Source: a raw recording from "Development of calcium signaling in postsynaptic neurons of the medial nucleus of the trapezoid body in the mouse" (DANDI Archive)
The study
The MNTB is an auditory brainstem relay of glycinergic neurons, each driven by a giant glutamatergic synapse, the calyx of Held. The authors image calcium in slices from mice aged one day to three weeks, spanning hearing onset (about day 12), while giving transmitter receptor agonists or trains of electrical stimuli, to ask how receptor-mediated calcium signalling changes with age.

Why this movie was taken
It is one of many recordings across ages and agonists; here DHPG, an agonist of group I metabotropic glutamate receptors, is applied to a postnatal day 21 slice (sex unknown). Widefield GCaMP fluorescence brightens as calcium rises. Left: fluorescence at fixed contrast, not bleach-corrected. Right: smoothed dF/F against the first 40 s, roughly bleach-corrected; dark grey is no change, black -6.3%, white +18.9%. Paired light and dark edges suggest tissue movement, slowly darkening cells may be bleaching, and bands or uniform shifts may be optical. Every second raw frame is shown (100 frames, about 6 s apart, 0 to 594.9 s), binned 4x4, without motion correction. Drug times and dose, and the spatial scale, are not recorded.

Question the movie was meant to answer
Does calcium change in MNTB cells during a recording with DHPG at this age, and if so when and in which cells, as distinct from movement, bleaching or optical shifts?

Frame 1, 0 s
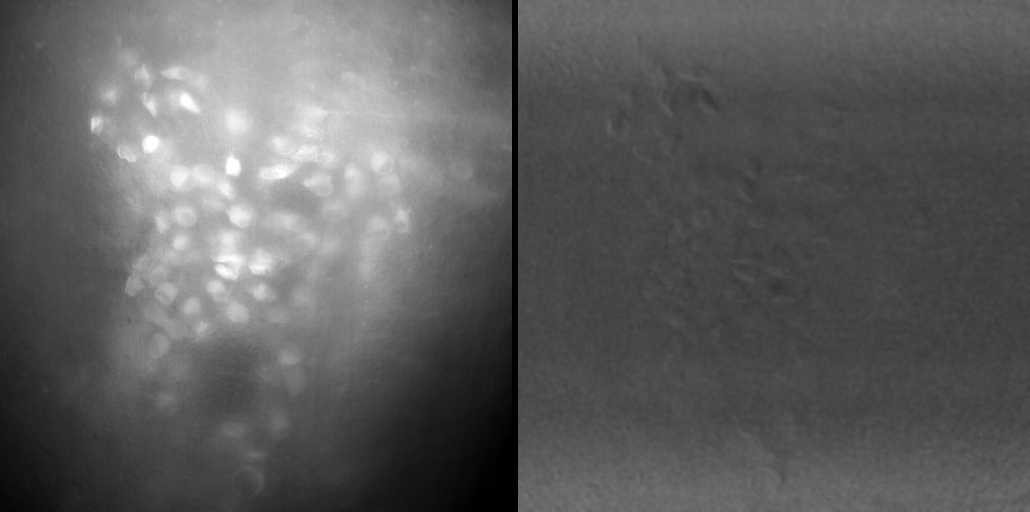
Principal neurons of the MNTB sit at rest here, a cluster of compact, rounded cell bodies without an obvious calcium response. In the intact brainstem each is driven by one calyx of Held wrapping its soma, and its glycinergic output gives precisely timed inhibition to sound-localisation circuits. At postnatal day 21, well past hearing onset, fast AMPA receptors dominate that synapse, as other work shows. DHPG bypasses them: it activates mGluR1 and mGluR5, which act through Gq and phospholipase C to make IP3 and release calcium from the endoplasmic reticulum, sometimes with added entry through membrane channels. The test is whether this slower pathway still works in mature cells.

GCaMP baseline brightness differs greatly between cells. Several somata show a brighter rim around a dimmer centre, probably a nucleus that largely excludes the sensor; a few are uniformly intense, which could mean high expression, sustained high calcium or damage from slicing, and one frame cannot separate these. Blurred cells lie deeper in the slice. In dF/F no soma stands out as a filled bright body; the thin paired edges around cells fit slight tissue movement, and the lighter bands crossing tissue with and without cells are probably optical.

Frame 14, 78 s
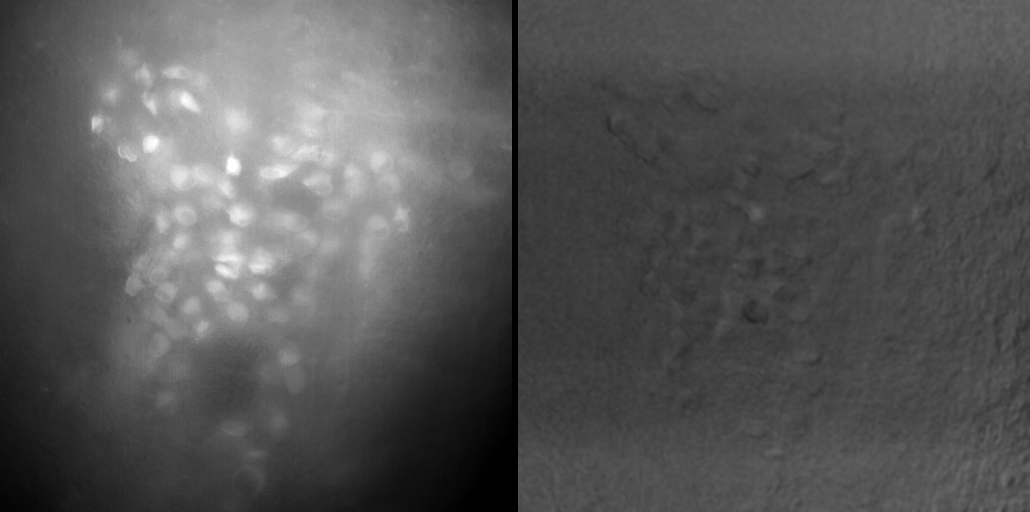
Most MNTB neurons stay at resting calcium, but two somata brighten in ways that look like real, cell-autonomous calcium rises. There is no coordinated response of the kind expected if bath-applied DHPG were driving IP3-mediated release across the nucleus. With drug timing unknown, this may simply precede its arrival.

A small neuron in the central cluster brightens within one 6 s step at 30 s, peaks near +3% around 48 s, fades from 60 s and is back near baseline by about 78 s. At 72 s a larger, strongly expressing neuron nearby steps up by about 2% and holds this at 78 s. Both signals fill the soma, while nearly all other somata stay within about 1% and the slice has moved by only a small fraction of a cell width, so movement or refocusing is unlikely. Spontaneous store release, a burst of firing or early mGluR activation could each explain them; the first begins within the 40 s used as baseline, so it may precede the drug. A neighbouring soma darkens by only about 1% over 60-78 s, and faint relief appears beside the nucleus, so slight movement is starting. The broad bands reverse sign across all tissue, which supports an optical origin.

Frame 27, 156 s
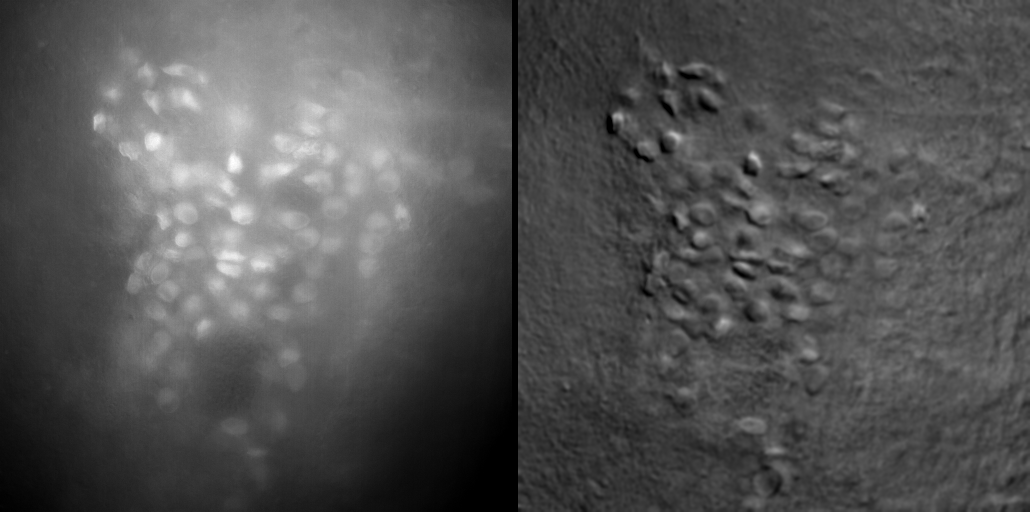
The strongly expressing central neuron gives the clearest calcium response so far, while the rest of the nucleus still shows no shared rise. After its step at 72 s the soma dips slightly at 84 s, climbs to about +5% by 114 s and declines slowly to about +4% by 156 s. The signal fills the cell body and survives correction for sideways movement, and until about 120 s almost no other soma changes comparably, so refocusing is a poor explanation for the rise. A stepwise climb followed by slow decay could be store release with added calcium entry, perhaps mGluR-driven. In another day-21 slice given DHPG, two adjacent somata rise abruptly and decline over minutes, so single-cell responses of this kind do occur, but without drug timing this one could be spontaneous.

Meanwhile the slice moves. By 90 s paired light and dark edges outline somata, and they strengthen through 156 s, mostly facing the same way, with similar relief in cell-poor tissue. The shift is mainly sideways at first; from about 126 s somata also change shape and show crisper rims, so the focal plane moves too, perhaps through tissue swelling or perfusion. Another small central soma and some cells toward the sparser side brighten only then, with dimming neighbours, so they are weak candidates. The general darkening around 102 s and later lightening include cell-poor tissue, so they are probably optical.

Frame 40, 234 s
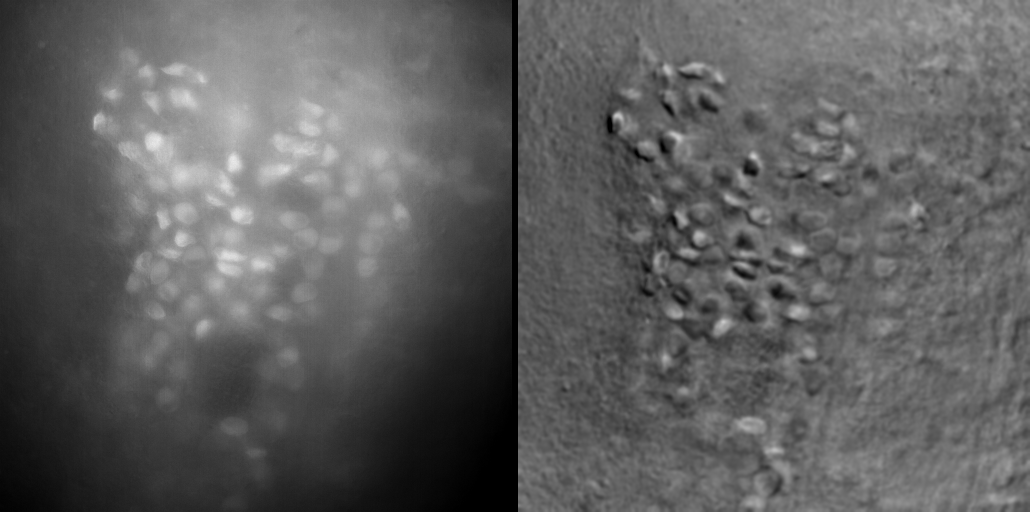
The central neuron's calcium signal keeps declining, and a scattered subset of other MNTB neurons brightens, most likely because the focal plane moves. The central soma falls from about +4% at 156 s to about +2.6% by 222-234 s. In the uncorrected view it becomes mainly edges, as a displaced cell would, but its body still stands above its starting level. A slow decay over about two minutes would suit calcium clearance after store release or entry, although changing focus makes the rate uncertain.

Between 198 and 222 s the other small soma in the central cluster, a neuron on the sparser side of the core and some cells along the nucleus's lower edge fill more brightly, and they remain raised at 234 s. This is not a fresh onset: the same cells had already gained signal by about 160 s, slipped back slightly by 186 s, and now rise again. Each turn accompanies a change in how sharply the somata are drawn, while neighbours stay dark or darken and some rims look smoother by 234 s. Refocusing explains that pattern better than mGluR-driven release, though a weak response is not excluded. The 222 s peak also coincides with brightening of cell-poor tissue, so part of it is probably optical. No nucleus-wide rise appears.

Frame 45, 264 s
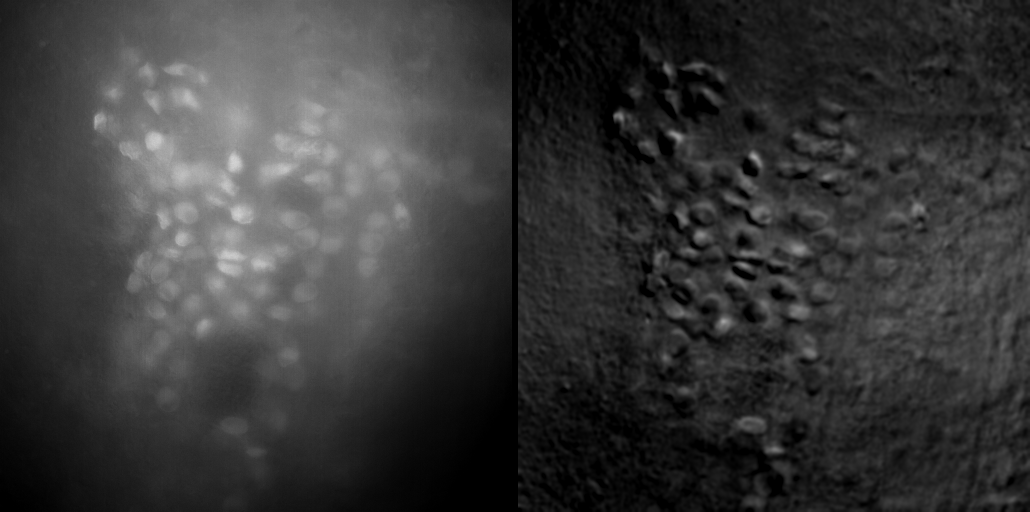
The scattered MNTB neurons that brightened after 192 s hold their raised signal through 252 s, then lose much of it together by 258 s. The small central soma and the cells along the nucleus's lower edge shrink from filled bodies toward partial crescents, while one soma on the sparser side of the core keeps more of its relative signal. A release response ending in several cells could look like this, but the fall coincides with rims and dim centres reappearing in neighbouring somata. The focal plane has therefore probably moved back toward its state at 156 s, which weakens the earlier case for mGluR-driven release in this subset.

The deep darkening at 258-264 s spans cell-free tissue as well as neurons, and takes only seconds. That is too abrupt for bleaching and too widespread for somatic calcium clearance, so it is probably a change in illumination or in the bath fluid. No nucleus-wide calcium response emerges.

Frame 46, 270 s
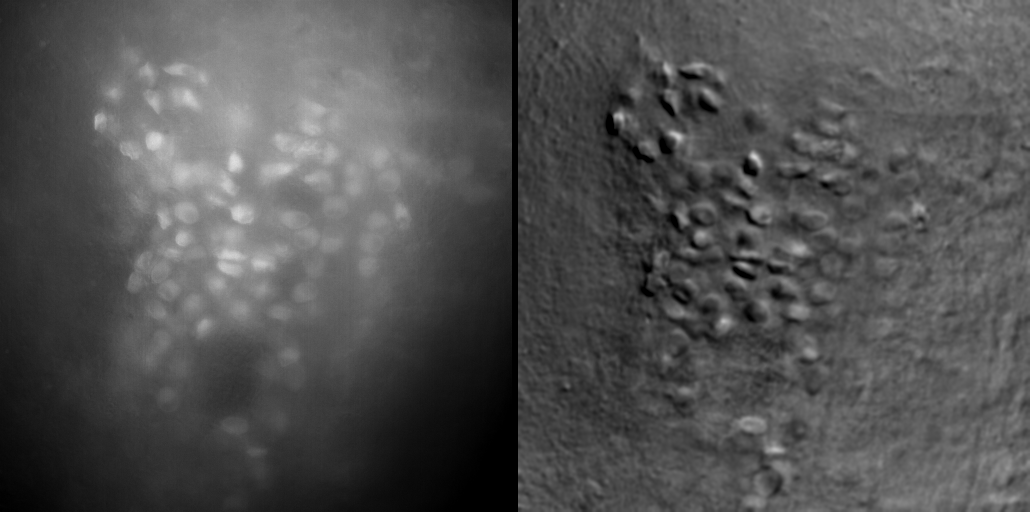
MNTB neurons show no new calcium response over these 6 s. The tissue-wide darkening lifts by more than half in one step, in cell-free tissue as well as in the nucleus, while the somata keep almost the same contrast with their neighbours. GCaMP signal from independent cells would not fall and recover in lockstep with cell-poor tissue, and bleaching would not reverse this way, so the dip was optical, as suspected, probably a brief change in illumination or in the fluid above the slice.

With that dip largely gone, the underlying state is the same: most somata carry paired light and dark edges, so the tissue remains displaced from its starting position. The small central soma and a few cells along the nucleus's lower edge stay partly brighter, as does an oval soma beyond the dark cell-poor patch. A weak sustained calcium elevation in those cells remains possible, but none rises further here, and displacement or refocusing explains them equally well.

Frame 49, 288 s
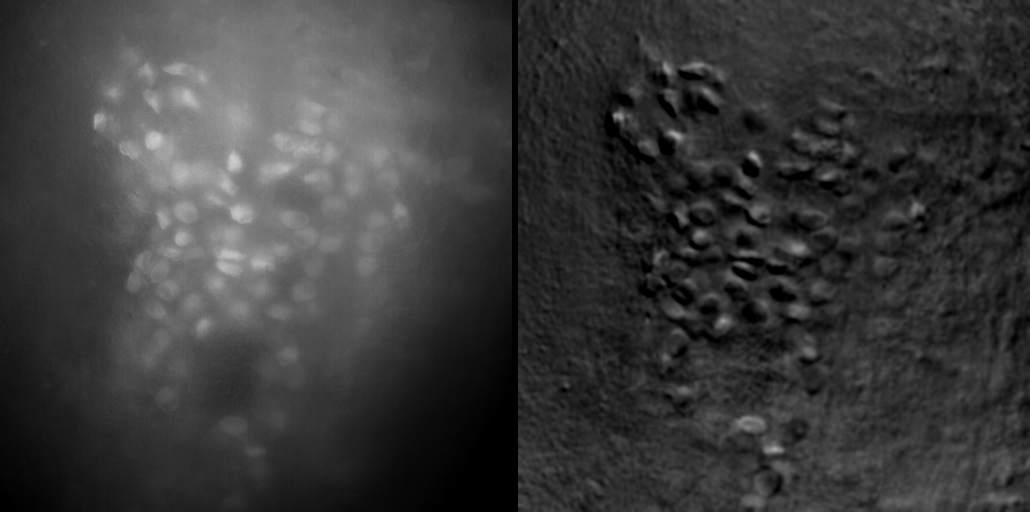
MNTB neurons again show no separate calcium response. From 276 s the whole slice dims, most clearly by 282 s and further by 288 s, in cell-poor tissue as much as in the nucleus. Individual somata keep nearly the same pattern of bright and dark edges. A fall in neuronal calcium would dim the cell bodies against their surroundings, so this second dip, slower than the one at 258-264 s, is probably optical too, such as drifting illumination or bath level.

The small central soma, the cells along the nucleus's lower edge and the oval soma beyond the cell-poor patch still stand above their neighbours, but none gains further. A few blurred, rounded somata on the sparser side look slightly more distinct as the background darkens. They may simply dim less than the tissue around them, and a small focus change could do the same, so they are weak evidence for mGluR-driven store release.

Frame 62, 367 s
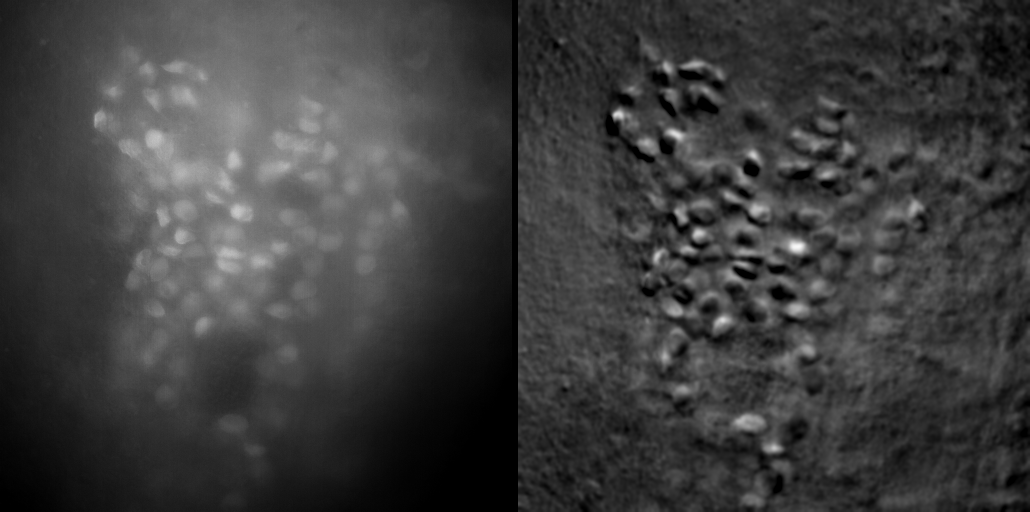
One MNTB neuron on the sparser side of the core gives the brightest single-cell signal in this stretch, but it is probably coming into focus rather than gaining calcium. It had been creeping up since about 126 s and climbs from roughly 5% to 10% above its starting level between 288 and 367 s. In raw fluorescence only a faint smudge is present there at 288 s; a compact soma with a definite outline has emerged by 343 s. Calcium would brighten a cell without redrawing its shape. The climb continues while the background is dim, darkest at 294 s and low until about 325 s before recovering by 343 s, so illumination alone does not explain it. Slow mGluR-driven release and entry, or calcium loading in an unhealthy cell, could still contribute, but the signal lacks the sharp onset or oscillations often seen with IP3-mediated release.

The other small central soma, lower-edge cells and oval soma beyond the cell-poor patch also gain modestly, dark crescents on other somata deepen in parallel, and many cells look softer in raw fluorescence by 367 s, as expected if displacement and refocusing continue. The central neuron that responded earlier brightens again slightly, but its outline has changed, so this too may be focus. Most neurons show no convincing response.

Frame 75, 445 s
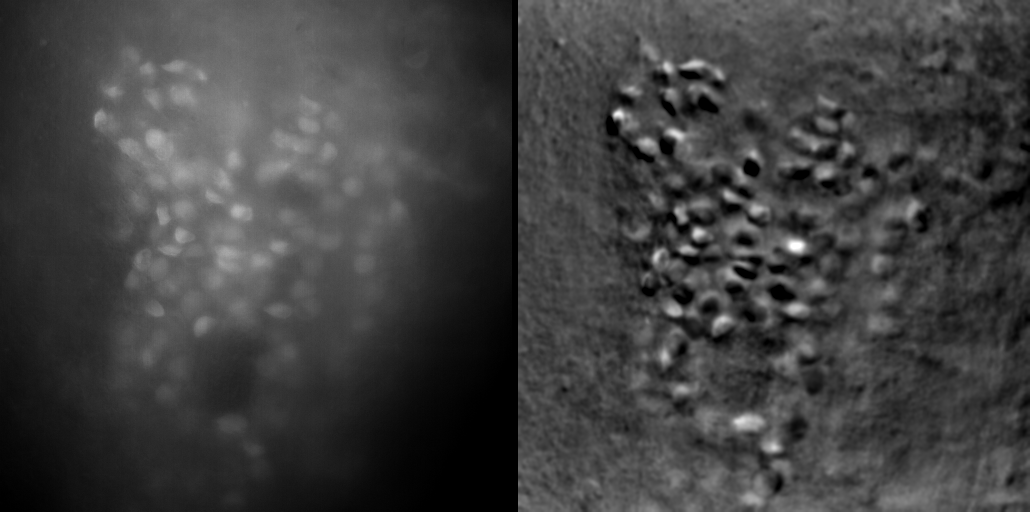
MNTB neurons change only slowly here, with no new nucleus-wide calcium response. The candidate neuron on the sparser side of the core gains a little more until about 403 s, then holds its compact, filled signal without decay or oscillation. It reaches the top of the display scale from about 379 s, so small later changes could be hidden there. In other neurons, group I mGluR activation often gives a release peak that declines as stores empty, sometimes to a plateau maintained by calcium entry. This signal could be such a plateau or lasting calcium overload, but it levels off as the tissue's drift slows, which fits a soma now lying in the focal plane of displaced tissue.

Some lower-edge cells and the oval soma beyond the cell-poor patch likewise stay raised. A few blurred somata on the sparser side become slightly more distinct, without strong dark partners. A weak rise in deeper cells is possible, but some rims look crisper in raw fluorescence by 445 s, so refocusing is at least as likely.

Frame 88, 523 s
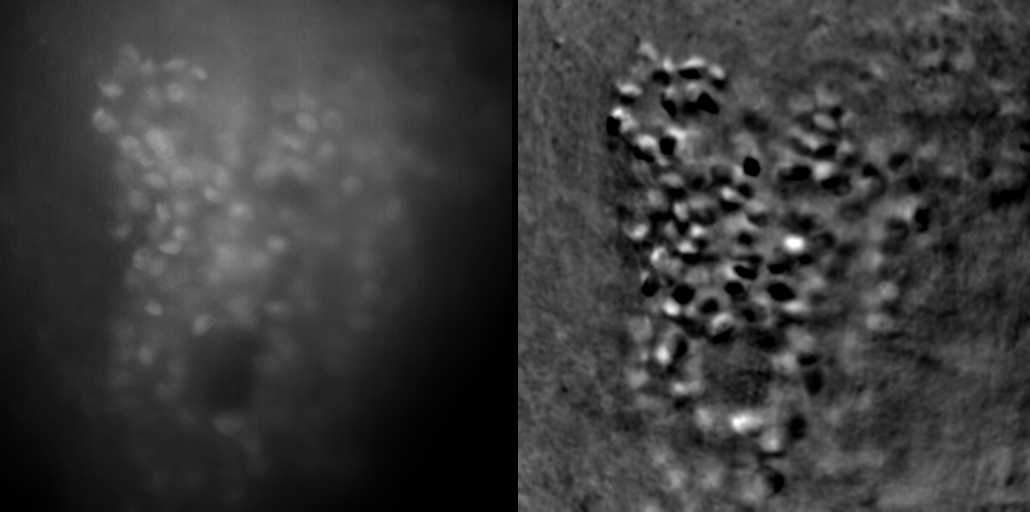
MNTB neurons show no new shared calcium rise; the slice shifts again instead, so the steady state at 445 s was only a pause. From about 481 s, dark crescents across the core deepen and widen into filled dark somata, while adjacent cells brighten. In raw fluorescence, several strongly expressing central neurons soften and fade by 523 s, as other somata along the nucleus's flank become more distinct. This exchange fits a moving focal plane. Bleaching could add to the dimming, but would not bring other cells into view, and mGluR-driven store release would not darken so many neighbours.

The candidate neuron on the sparser side keeps its filled signal, again without decay or oscillation. Its soma also looks rounder and more compact in raw fluorescence, so refocusing probably contributes, though sustained calcium entry or overload remains possible. Several lower-edge cells lose filled signal while the oval soma beyond the cell-poor patch stays bright, which further weakens the case for a shared DHPG response.

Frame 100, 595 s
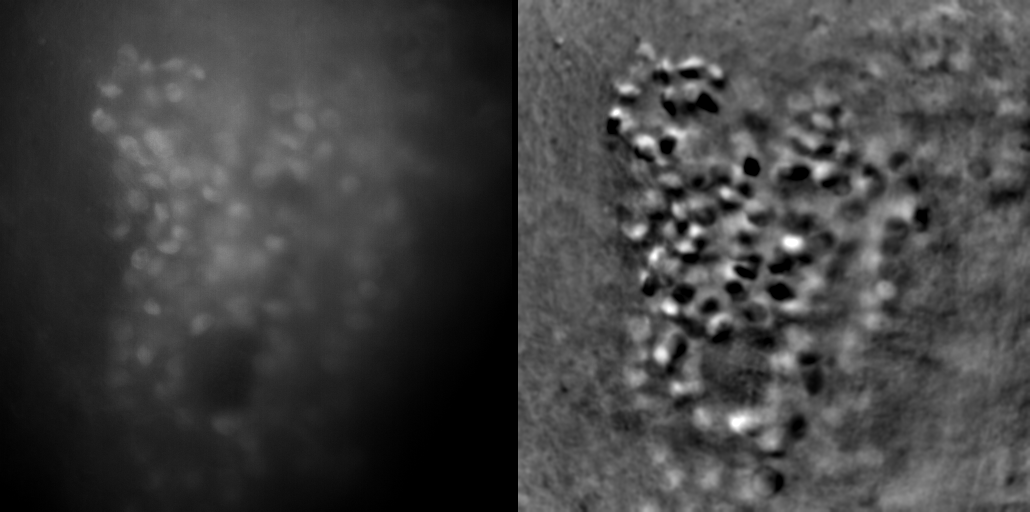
MNTB neurons end the recording without a shared calcium response. From 523 to 595 s nearly every soma keeps its own pattern of bright and dark edges, so the slice has probably settled again in its displaced position. Brightness across the slice dips briefly at 553 s, falls again around 571-583 s and recovers by 595 s in the bleach-corrected view. Cell-poor tissue follows much the same course, so the apparent late gain in somata on the sparser flank is probably optical.

The candidate neuron on the sparser side of the core stays filled and near the display limit, and the oval soma beyond the cell-poor patch also persists. Refocusing is the simplest explanation for such steady signals, though sustained calcium entry or overload is not excluded.

Over the whole movie, calcium probably rises in two central neurons, one at 30-66 s and one from 72 s, before the focal plane changes much. Neither can be tied to DHPG without drug timing. The absence of a nucleus-wide rise would fit weak group I mGluR signalling at this age, but focus drift could hide small responses, so this slice cannot show that the pathway is lost.

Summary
MNTB principal neurons are glycinergic relay cells, each driven by one calyx of Held. DHPG tests a slower route: group I mGluRs acting through Gq and IP3 to release stored calcium, which GCaMP would report as brightening that fills the soma. At 0 s the neurons sit at baseline, with widely differing brightness. Two central neurons then show probable calcium rises. A small one brightens abruptly at 30 s, peaks near +3% and is back near baseline by about 78 s. A larger one steps up at 72 s, climbs to about +5% by 114 s and declines slowly to about half of that by 222-234 s. Paired edges show the slice moving from 90 s, and the focal plane changes from about 126 s. A scattered subset brightens by about 160 s and again at 198-252 s, then partly fades at 258 s, in step with focus. One neuron on the sparser side climbs gradually from about 126 s to 403 s and stays bright to 595 s, but its outline only emerges in raw fluorescence as it brightens. Tissue-wide dips at 258-264, 282-325, 553 and 571-583 s include cell-poor tissue, so they are probably optical. No rise shared across the nucleus appears.

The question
The movie answers only partly. Calcium probably does change in two neurons: the small central soma, seen raised at 48 s, and the larger central soma, seen at 114 s. Both signals fill the cell body and survive correction for movement, while nearly all other somata hold steady. There is no large, synchronous rise across the nucleus. Later gains, including the scattered subset at 234 s and the persistently bright soma at 445 and 595 s, follow changes in focus and are better explained by cells entering the focal plane. Without drug timing, neither early rise can be tied to DHPG; the first starts within the 40 s baseline and may well be spontaneous. A weak response could also be hidden once focus drifts.

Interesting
1. The two early rises differ in form: one is brief and flat-topped, the other climbs in two steps and decays over minutes. The second could be store release followed by calcium entry, and in another day-21 slice given DHPG two adjacent somata also rise abruptly and decline over minutes. Confidence that they are calcium is fairly high, that DHPG caused them low. Timed drug delivery, mGluR1/5 antagonists and vehicle controls would test the cause.

2. Some somata have bright rims around dim centres, while others are evenly filled. The sensor may be excluded from healthy nuclei and enter them in stressed or overexpressing cells; in injured neurons, calcium overload lets GCaMP into the nucleus and gives a filled look (PMC11232372). Confidence is moderate that the patterns differ, low on the cause here, since focus alters them. Confocal imaging with nuclear and viability dyes would test it.

3. The slice shifts by roughly a third of a soma diameter, by different amounts and directions in different parts of the nucleus, as flank somata become visible and central ones fade. Uneven movement fits swelling or relaxation of the tissue better than stage drift alone. Confidence in movement is high, and moderate in tissue deformation. Fixed beads on the chamber, repeated z-stacks and vehicle controls would distinguish them.

